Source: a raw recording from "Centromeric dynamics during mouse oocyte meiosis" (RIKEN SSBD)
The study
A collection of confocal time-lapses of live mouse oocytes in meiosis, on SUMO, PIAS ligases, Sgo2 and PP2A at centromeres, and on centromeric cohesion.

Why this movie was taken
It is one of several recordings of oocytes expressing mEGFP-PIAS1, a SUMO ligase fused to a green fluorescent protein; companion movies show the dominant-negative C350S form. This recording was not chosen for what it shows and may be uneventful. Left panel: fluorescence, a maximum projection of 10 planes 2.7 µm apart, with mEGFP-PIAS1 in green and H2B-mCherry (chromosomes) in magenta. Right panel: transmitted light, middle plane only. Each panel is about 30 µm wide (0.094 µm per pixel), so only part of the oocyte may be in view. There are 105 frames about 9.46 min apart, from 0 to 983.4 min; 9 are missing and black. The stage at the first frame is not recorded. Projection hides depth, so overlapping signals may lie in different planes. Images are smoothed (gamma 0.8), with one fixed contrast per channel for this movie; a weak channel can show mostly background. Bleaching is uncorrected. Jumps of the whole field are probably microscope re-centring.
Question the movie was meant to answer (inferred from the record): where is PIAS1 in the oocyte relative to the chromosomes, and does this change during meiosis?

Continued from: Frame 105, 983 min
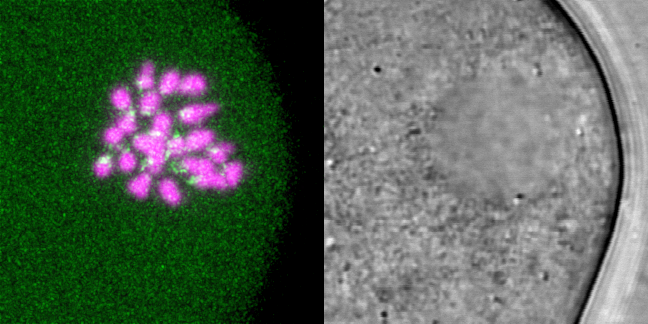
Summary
A mouse oocyte leaves prophase, separates homologues, then keeps sister chromatids joined for meiosis II. Here the germinal vesicle broke down between 19 and 28 min, probably through CDK1 activation, and chromatin condensed into about 20 bivalents. These ringed the early spindle (76–104 min), then stretched along a bipolar axis from 142 min, as expected if opposing kinetochore pulls meet chiasmata and arm cohesion. Individual bivalents repeatedly left and rejoined the set until a metaphase I plate formed by 435–444 min.

Homologues separated between 482 and 501 min, probably after separase cut arm cohesin, and a polar body formed from 520 min, but its boundary was lost from view between 662 and 681 min. No nucleus re-formed. Dyads resolved by 577 min and stayed paired to 983 min, consistent with protected centromeric cohesin, but formed no confirmed metaphase II plate. mEGFP-PIAS1 left the nucleus at breakdown, accumulated in the cytoplasm from about 104 min, and coated the chromosomes from metaphase I onward. It marked the division site (520–634 min) and formed chromosomal foci at 558–605 min and again from about 842 min.

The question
The movie answers this largely. PIAS1 follows prophase chromatin at several times the cytoplasmic level, then disperses at breakdown. On bivalents it is not detectable at first, weakly enriched by 378 min, and about 1.5 times the nearby cytoplasm on the metaphase I plate (482 min). It stays through anaphase, rises to about 2.5 times by 567 min with bright foci, falls to about 1.6 times by 634–738 min without leaving, and rises again with new foci from 842 to 983 min. Many foci lie between lobes, and one at the apex of a V-shaped dyad, suggesting a near-centromeric position, unproven without a centromere marker.

Accumulating fusion protein makes early binding hard to judge. It does not explain everything: on-chromosome PIAS1 tripled its excess from 378 to 482 min, fell after 586 min and rose again after 785 min while the diffuse level changed little. Bleed-through from H2B-mCherry is also unlikely, since one companion C350S recording shows no chromosomal excess at similar H2B brightness.

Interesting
1. PIAS1 gathers on bivalents before homologues separate. Companion recordings of the same construct agree: one shows foci before anaphase, and another gains them without visibly separating its homologues. Recruitment may therefore follow elapsed time or cell-cycle state rather than anaphase, and the C350S recording suggests it needs ligase activity. Confidence is moderate, from few oocytes. Compare wild type and C350S at matched expression, with a centromere marker.

2. The polar-body boundary is lost by 681 min, the second set aligns in parallel rods at 766 min, and two sets appear to share cytoplasm by 946 min, so the furrow probably regressed. Confidence is moderate, since rolling and a single transmitted plane could mislead. A membrane dye with full-depth imaging would test this; H2B-mCherry-only oocytes and lower light doses would show whether PIAS1 expression or phototoxicity contributes.

3. PIAS1 also concentrates at the division site, peaking near 548–558 min and fading before the boundary is lost. It could promote SUMO attachment to midzone or midbody proteins, but function is unknown. Co-image tubulin and a midbody marker, and compare C350S with mEGFP alone.

